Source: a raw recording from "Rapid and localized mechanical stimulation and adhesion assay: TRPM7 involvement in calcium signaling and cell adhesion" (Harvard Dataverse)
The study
The authors vibrate the gel beside single human umbilical vein endothelial cells (HUVECs) with a glass probe and follow calcium, comparing gel coatings in one series and TRPM7 siRNA with non-targeting siRNA in another.

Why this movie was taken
It is one of many recordings in the siRNA series, made to compare many cells per condition; this is a non-targeting control, electroporated 2 days earlier, on fibronectin-coated polyacrylamide (20 kPa) at 37 C. It was not selected for what it shows. Left: DIC. Right: same field, YPet/ECFP ratio of the Cameleon sensor (higher = more calcium); log colours: blue 1.5 or less, cyan 2.0, green 2.7, yellow 3.7, red 5 or more. Brightness follows sensor fluorescence; colour in dim areas is unreliable. 40x widefield, about 0.4 µm per pixel (inferred). 23 unevenly spaced frames: 1-6 at 0-150 s, every 30 s; 7-15 at 275-326 s, about 6-8 s apart; 16-23 at 356-566 s, every 30 s. The stimulus falls in the unfilmed gap between frames 6 and 7: a probe set about 6 µm from the cell edge, vibrated briefly (about 207 Hz), then lifted. Its position is not logged. Fluorescence was smoothed and background-subtracted; no bleach or drift correction.

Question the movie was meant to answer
Does the calcium ratio in this control cell differ before and after the vibration, and if so where and for how long?

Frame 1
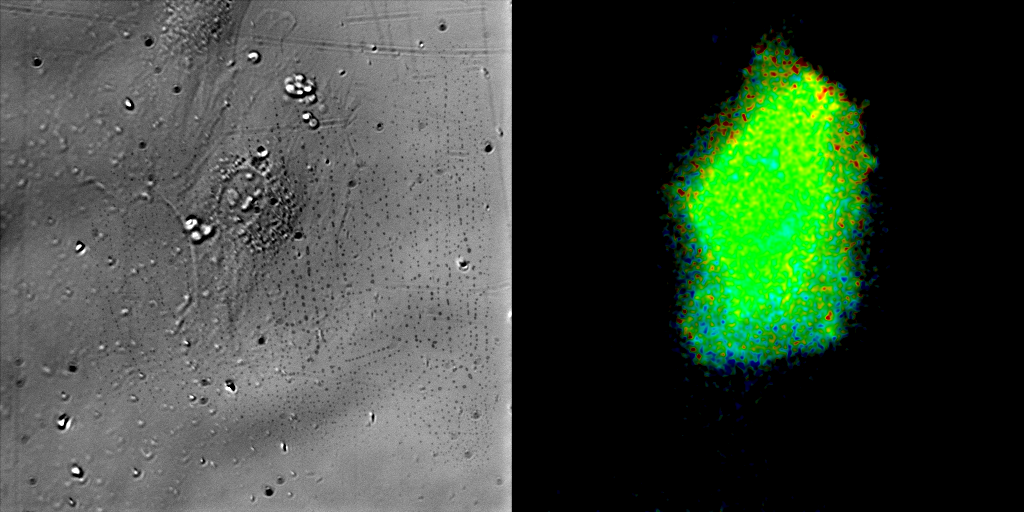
A single endothelial cell is spread on soft, fibronectin-coated gel, gripping it through integrin adhesions linked to actin. Endothelial cells normally keep cytosolic calcium low, near 100 nM, by pumping it out across the plasma membrane and into the ER. In earlier work with a similar vibrating probe, HUVEC responses needed external calcium and were reduced by blockers of stretch-activated channels, while cell-wide spread needed phospholipase C and ER stores (PMC3203865). TRPM7 is the candidate channel in this series; the non-targeting siRNA should leave its expression intact, so this cell tests whether vibration of the nearby gel raises calcium, and where.

Before stimulation, the cell looks well attached: DIC shows a thin, broad lamella around a nucleus with distinct nucleoli and a granular, organelle-rich perinuclear zone. Cameleon fills the cell, while the neighbour at its upper end shows no signal and probably does not express the sensor. The ratio is about 2.5 to 3.0 across the body, without a local hot spot I would trust. Five other cells of the series rest near 1.5 to 1.8, so this cell may have unusually high resting calcium, or its sensor may be dim enough for background to inflate the ratio. It leans higher toward the neighbour's end and lower, near 2.3, at the opposite end; the extreme speckles lie in the thin margin, where signal is too weak to read. A single uncalibrated frame cannot establish a steady baseline; the next five must.

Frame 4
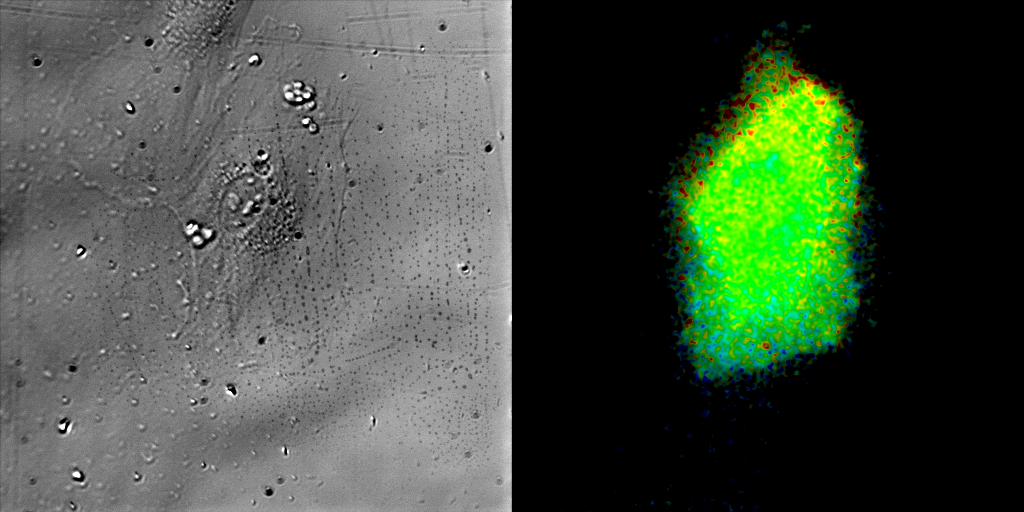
The unstimulated cell is still holding its calcium near baseline, but the baseline may not be perfectly flat. Across the body the Cameleon ratio edges up over these frames, mostly in the half toward the neighbour, from about 2.8 to about 3.0 by eye, while the opposite end stays lower. No wave or discrete calcium transient appears. Slightly more resting entry than pumping could cause such a creep, but YPet and ECFP bleaching or a focus shift could too, so I would not yet call it signalling. Two small low patches persist near the nucleus and granular zone; their constancy suggests organelles excluding sensor or adding autofluorescence, rather than local calcium dips.

The margin on the far side from the thin process draws in by a few micrometres, and DIC shows its edge more sharply. This is probably ordinary actomyosin-driven retraction and ruffling. Cell and gel debris shift together, so that part is drift. By the acquisition schedule this frame is nearer 90 s.

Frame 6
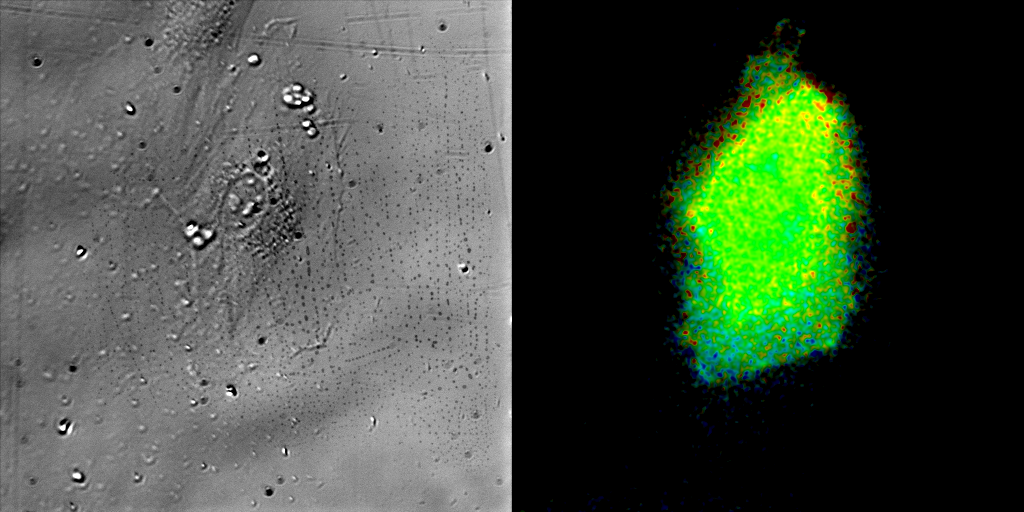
The resting cell keeps its calcium level: the slight rise suspected earlier does not continue, so a sustained climb in calcium entry now looks less likely. The Cameleon ratio stays near 2.8 to 3.0 across the thick body, still lower, about 2.4, at the end away from the neighbour, with no wave or transient. Both low patches, by the nucleus and by the granular zone, persist at much the same contrast, as fixed organelles would.

The margins are livelier than the calcium. The thin process thickens into an irregular ruffle, then its outer part is lost from DIC, leaving a short, straight strand at the cell corner. It may have retracted under actomyosin tension, or flattened out of view. It lies beyond the detectable sensor signal, so it is either a very thin part of this cell or the edge of an unlabelled one. The side margin away from it has drawn in by some 4-5 µm since the start. A new ridge at the lower margin on that side suggests ruffling. Near the neighbour, faint sensor signal now traces the hooked edge, which fits a thin lamella of this cell.

By the schedule this is about 150 s, the last frame before stimulation.

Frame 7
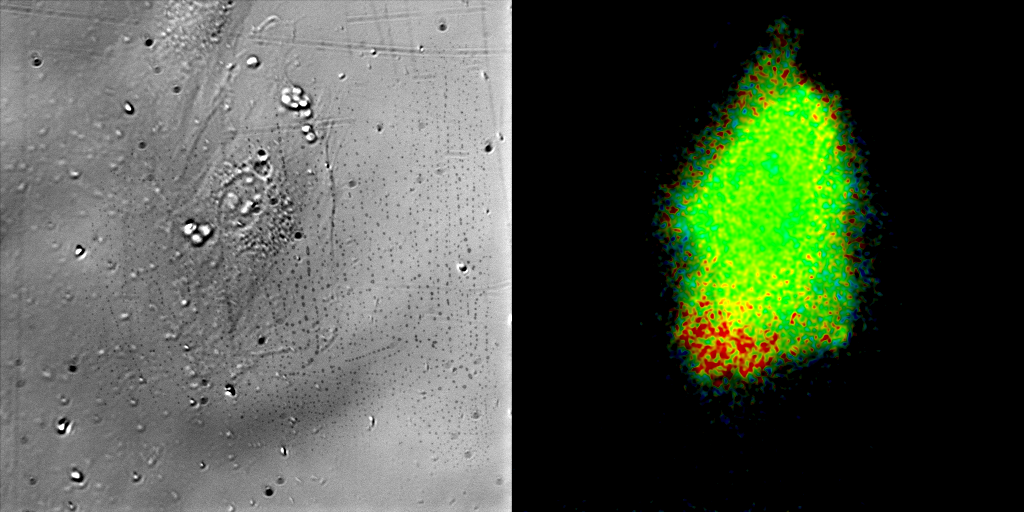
The endothelial cell now has high calcium at one corner of the end facing away from the neighbour. By the schedule this is about 275 s, the first frame after vibration. That corner read about 2.4 at baseline; its Cameleon ratio now averages at least 4.2, with many spots at 5 or more. The area above 3.7 measures roughly 30 by 40 µm and grades into the nearby body, up about 10%, while the centre and the neighbour's half still read baseline. The other corner of that end rises much less.

Calcium probably entered there through force-sensitive channels, TRPM7 being one candidate, while buffering and pumping limit its spread so far. In earlier work such gel vibration strained the near side of a cell most, and about a fifth of untreated HUVECs responded only there (PMC3203865). Five other recordings of this series rise first or most at the same side of the field, which suggests that the probe stood there and makes a spontaneous event less likely. Onset is unfilmed, but a far half still at baseline argues against the remnant of a recent cell-wide wave. Sensor is dim at the corner, though other thin margins show no comparable rise. The cell remains spread; its upper side margin has drawn in a few micrometres further across the gap, with a sharper fold in DIC.

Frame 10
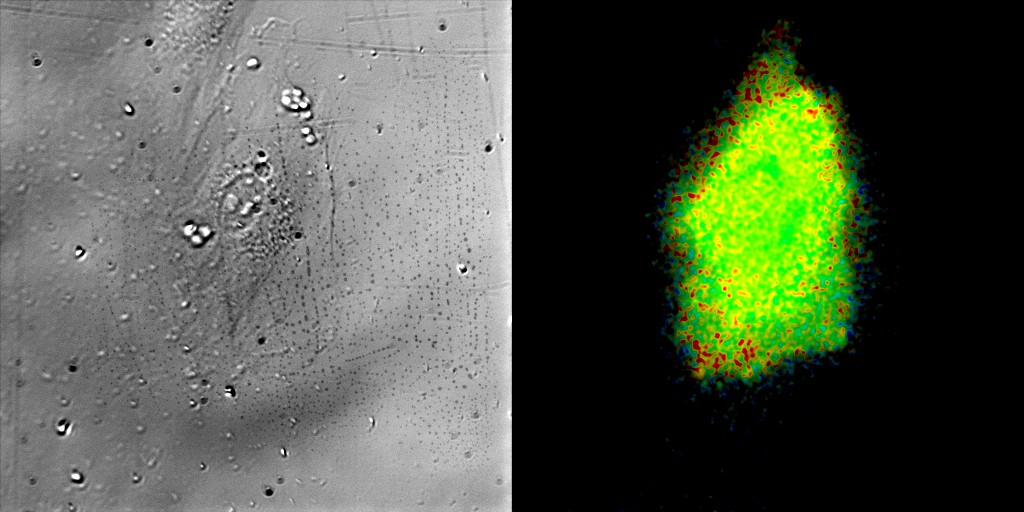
The cell is clearing the calcium from its corner while a weaker rise spreads through the rest of the cytoplasm. By the schedule only about 20 s have passed (this is near 294 s). The area with a Cameleon ratio above 3.7 halves within about 6 s and is down to roughly a sixth by 12 s; the corner's average falls from about 4.2 to 3.5, with high spots left at the extreme margin. Pumps in the plasma membrane and ER, along with diffusion into the body, probably remove calcium faster than it now enters.

Meanwhile the centre climbs gradually from about 3.0 to 3.2. The rise is staggered: the region beside the corner was already up in the first post-vibration frame, the centre follows by about 287 s and the neighbour's half by about 293 s. I see no sharp wavefront, and the gain is only 5-10%, but the order fits a weak signal passing inward. IP3, with an effective diffusion coefficient estimated near 100 µm²/s (PMC9941478), could cover about 60 µm in 20 s and evoke modest ER release; calcium diffusing from the corner could add to it nearby. Fast imaging alone is an unlikely cause, since the unresponsive half of another control filmed as quickly stayed within about 1%. The far half dipped slightly in the first post-vibration frame, so part of its rise may be recovery.

DIC shows no matching retraction, so shape change does not explain the fading corner.

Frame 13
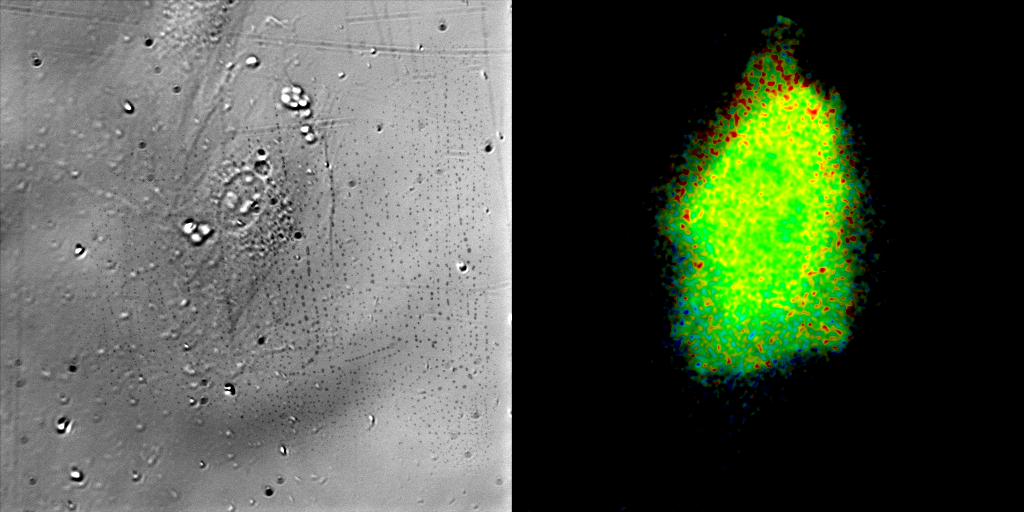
The cell has cleared most of the calcium from the corner that responded, and its usual gradient is back. By the schedule this is about 313 s, nearly 40 s after the first post-vibration frame. The corner's remaining high spots thin out step by step, and its Cameleon ratio falls from about 3.3 to 2.7, still some 12% above its pre-stimulus 2.4. Local entry has therefore probably subsided enough for pumps and diffusion to win, with an overall decay time near 25 s.

The adjacent part of the body also falls back, from about 15% above baseline to 8%, while the centre holds near 3.2 and the neighbour's half stays 6-7% up. The remaining elevation is therefore no longer concentrated at the corner but spread almost evenly along the cell. That fits a signal that moved inward as its source shut down, without a sharp wavefront. The gain is modest and flat, so a small focus or background offset could still contribute. Scattered high spots at the other far corner are too noisy to call a second response.

The low patches by the nucleus and granular zone persist while calcium changes elsewhere, supporting an organelle effect. DIC shows no clear retraction, so the corner recovers without an obvious shape change.

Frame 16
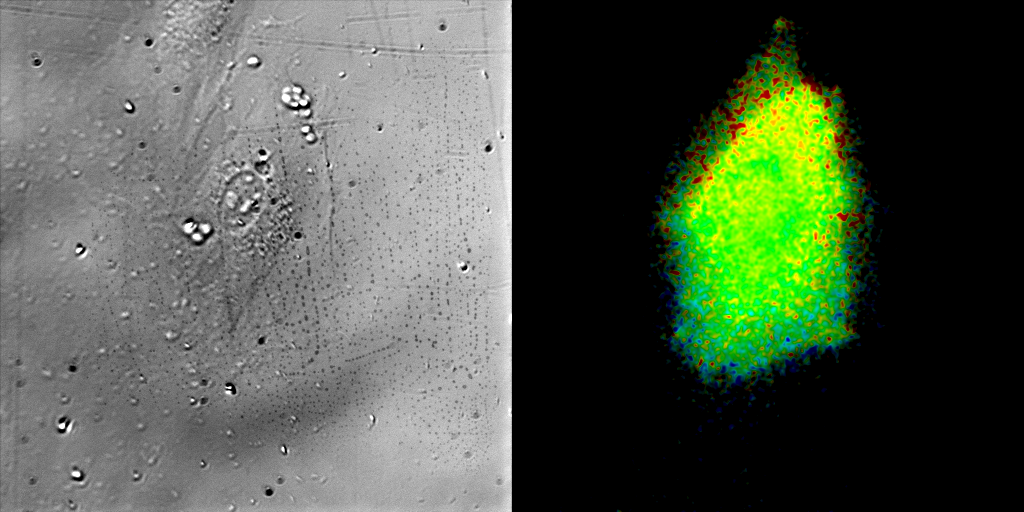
The cell is finishing the clearance of calcium from the corner that responded. By the schedule this is about 356 s, roughly 80 s after the first post-vibration frame. The corner's Cameleon ratio drifts down to about 2.6, within about 6% of its starting level, with no new coherent high patch. Pumping probably still slightly exceeds entry there, so channels opened by the vibration have likely closed.

The central body stays near 3.2, with no second transient. What remains of the rise now sits mainly in the centre and the neighbour's half, about 6-9% above baseline, while the end that responded first is only about 5% up. The far half thus recovers last, as expected if calcium release or entry there began later, although its extra step up in this one frame is close to the noise. The other far corner stays noisy without a trend. Some high specks persist in the thin margins toward the neighbour, where sensor is too dim to call calcium entry.

DIC shows no clear retraction, but the sensor margin on the side of the former thin process has crept outward by a few micrometres since the start, probably slow lamella extension.

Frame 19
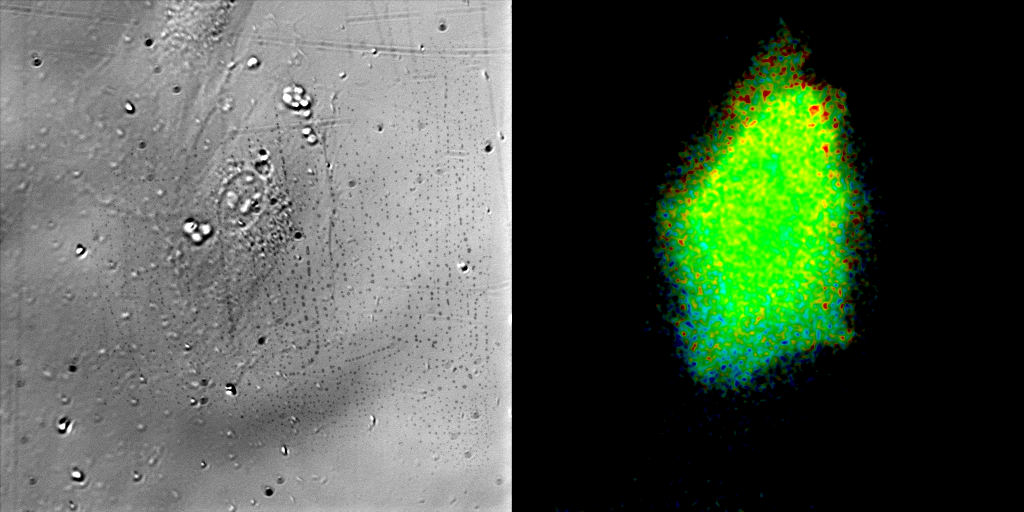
The cell's cytosolic calcium returns to its resting level across the body as well as in the corner that responded. By the schedule this is about 446 s, some 170 s after the first post-vibration frame. The central Cameleon ratio slips from about 3.2 to 3.0, its pre-stimulus value, by about 416 s, then levels off. The corner reads about 2.4-2.5, also its starting level, and no new patch or wave appears. Pumping across the plasma membrane and into the ER probably outpaced entry until rest was restored, on a slower course in the body than in the corner.

This reversal makes steady ECFP bleaching, which would keep raising the ratio, a weak explanation for the body's earlier rise. A decline that stops at the old baseline in every part of the cell also argues against continuing YPet bleaching, so a small real calcium change fits best. High specks along the margins toward the neighbour thin out as the body falls.

DIC shows the cell still spread. A ruffled strand becomes clear again near where the thin process was lost before stimulation, so that edge had not gone for good; the sensor margin on that side keeps edging outward.

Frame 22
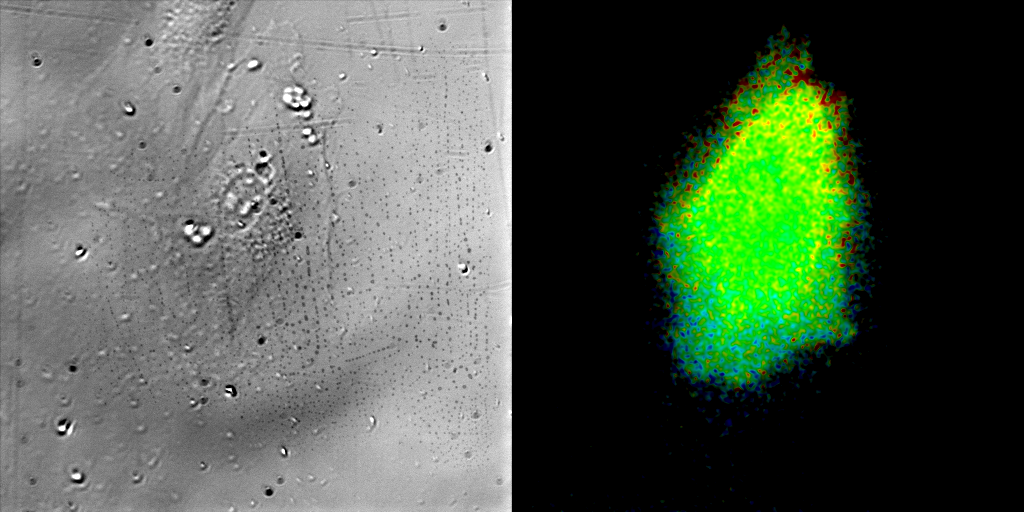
The cell is holding its calcium at rest, with no second transient. By the schedule this is about 536 s, some 260 s after the first post-vibration frame. The central Cameleon ratio stays near 2.9, within about 3% of its pre-stimulus level, so resting entry and pumping now look about balanced. The corner that responded stays near 2.4-2.5, its own starting level, and the low-ratio zone at that end reaches no further into the body than before.

The stable plateau supports a brief local rise, mostly cleared within about 40 s and gone within about two minutes, and a weaker body-wide change that arrived slightly later and also faded in about two minutes. One cell cannot show that TRPM7 caused either.

The margins remain active: the hooked lamella edge near the neighbour thickens into a clear ruffle, and sensor signal fills it, confirming that it belongs to this cell. A short ridge also rises at the margin of the end that responded, then flattens, and the ruffled strand on the process side stays visible. None coincides with a coherent calcium rise. Focus begins to soften in the last two frames, which could blur or widen fine edges.

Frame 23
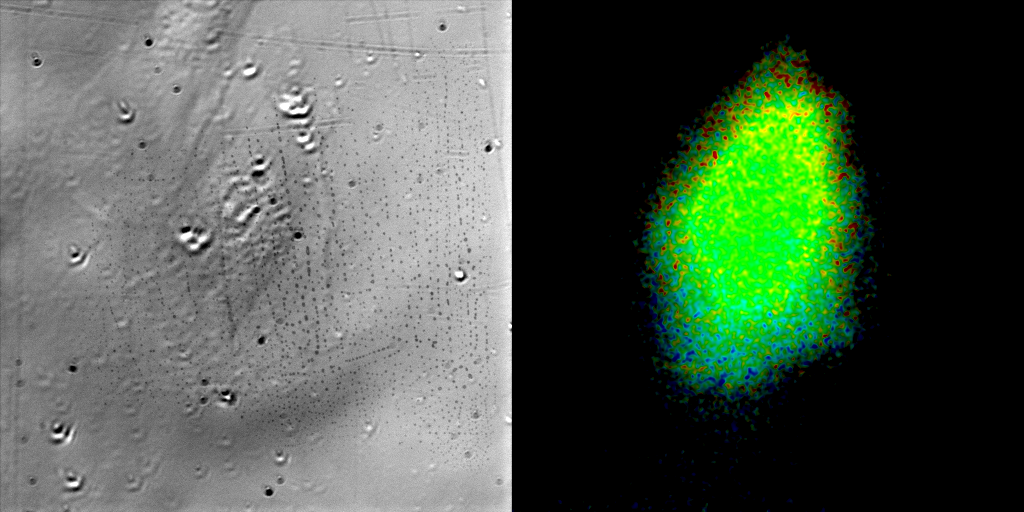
The cell ends the recording with its calcium still near rest, so entry and pumping probably remain balanced. The central Cameleon ratio stays near 2.9, with no second transient or wave. The corner that responded reads about 2.4. All regions are within about 4% of baseline and slightly below it, but the focus has shifted: nucleus, granules and gel debris all blur in DIC. The sensor outline softens and widens with them, so I would read neither spreading nor a real calcium fall into this frame.

The shift is a useful accidental test. Defocus produced no coherent high patch at the corner and if anything smoothed the specks in the dim margins, which somewhat weakens focus as the explanation for the post-vibration rise, although a shift the other way might act differently.

This cell therefore differs before and after vibration mainly at one corner, which decays over roughly 40 s after filming resumed and is back at rest by about two minutes. A weaker rise of up to about 10% reaches the body 10-20 s later and also lasts about two minutes. The unfilmed onset leaves the true peak and the channel unresolved.

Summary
This endothelial cell holds cytosolic calcium steady by balancing slow entry against pumping out of the cell and into the ER; force reaching its adhesions can open calcium-permeable channels. From 0 to 150 s the Cameleon ratio stayed near 2.8-3.0 in the thick body and near 2.4 at the end facing away from the neighbour, with no transient. At 275 s, the first frame after vibration, one corner of that end averaged at least 4.2, with spots at 5 or more, over about 30 by 40 µm, while the neighbour's half was still at baseline. The high area halved within about 6 s; the corner was 12% above baseline by about 311 s and at rest by about 416 s, probably through closing of entry, pumping and diffusion. Meanwhile a rise of 5-10% reached the centre and then the neighbour's half within about 20 s, held, and faded by about 416 s. No sharp wave crossed the cell, but the elevation shifted from the corner toward the neighbour's end. The cell remained spread; one side margin drew in by about 6 µm, mostly before filming resumed, the other crept outward, and a thin ruffled strand disappeared and later re-formed. Focus was lost in the last frame, so its apparent widening there is not spreading.

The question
Yes, with limits on cause. The ratio differs after vibration, mainly at one corner away from the neighbour. Frames 1-6 lack the high patch, frame 7 (275 s) shows it, and frames 8-13 show it decaying with a time constant near 25 s; it is gone by about frame 18. A weaker body-wide rise appears in frames 8-16 and is gone by about frame 18. By the size of the far rise against the near one (about 7-9% against 30%), this would count as a local response in the group's earlier scheme, as did about 20% of their untreated cells (PMC3203865). Vibration is the likely trigger: five other recordings in the series also rise first or most on the same side of the field after the gap, though the probe is not logged here. The 125 s gap hides onset and peak, and one control cell cannot say whether TRPM7 carried the calcium.

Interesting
First, the resting ratio is both high and uneven: about 2.4 at the end that later responded and 3.0 in the body, against 1.5-1.8 and nearly even in five other cells of the series. This could mean raised resting calcium, or dim sensor with background error. I am confident of the pattern, not of its cause. A calcium-insensitive Cameleon, or calibration with ionomycin, would separate these.

Second, the corner and body follow different courses: the corner falls while a weak rise appears progressively later toward the neighbour's end. Inward diffusion of IP3 with modest ER release would fit the 10-20 s delay. Confidence is moderate for the order and low for the mechanism, since the far rise is small and starts from a slight dip. Continuous filming through vibration, with ER stores emptied by thapsigargin or phospholipase C blocked, would test it.

Third, the margins remodel without matching calcium rises: one side draws in before and across stimulation, and ruffles form and vanish at rest. Local actomyosin activity may suffice without a large calcium transient. Confidence is moderate for the remodelling and low for independence, since thin margins are poorly measured. A membrane-targeted calcium sensor imaged with labelled actin, with and without BAPTA loading, would help.

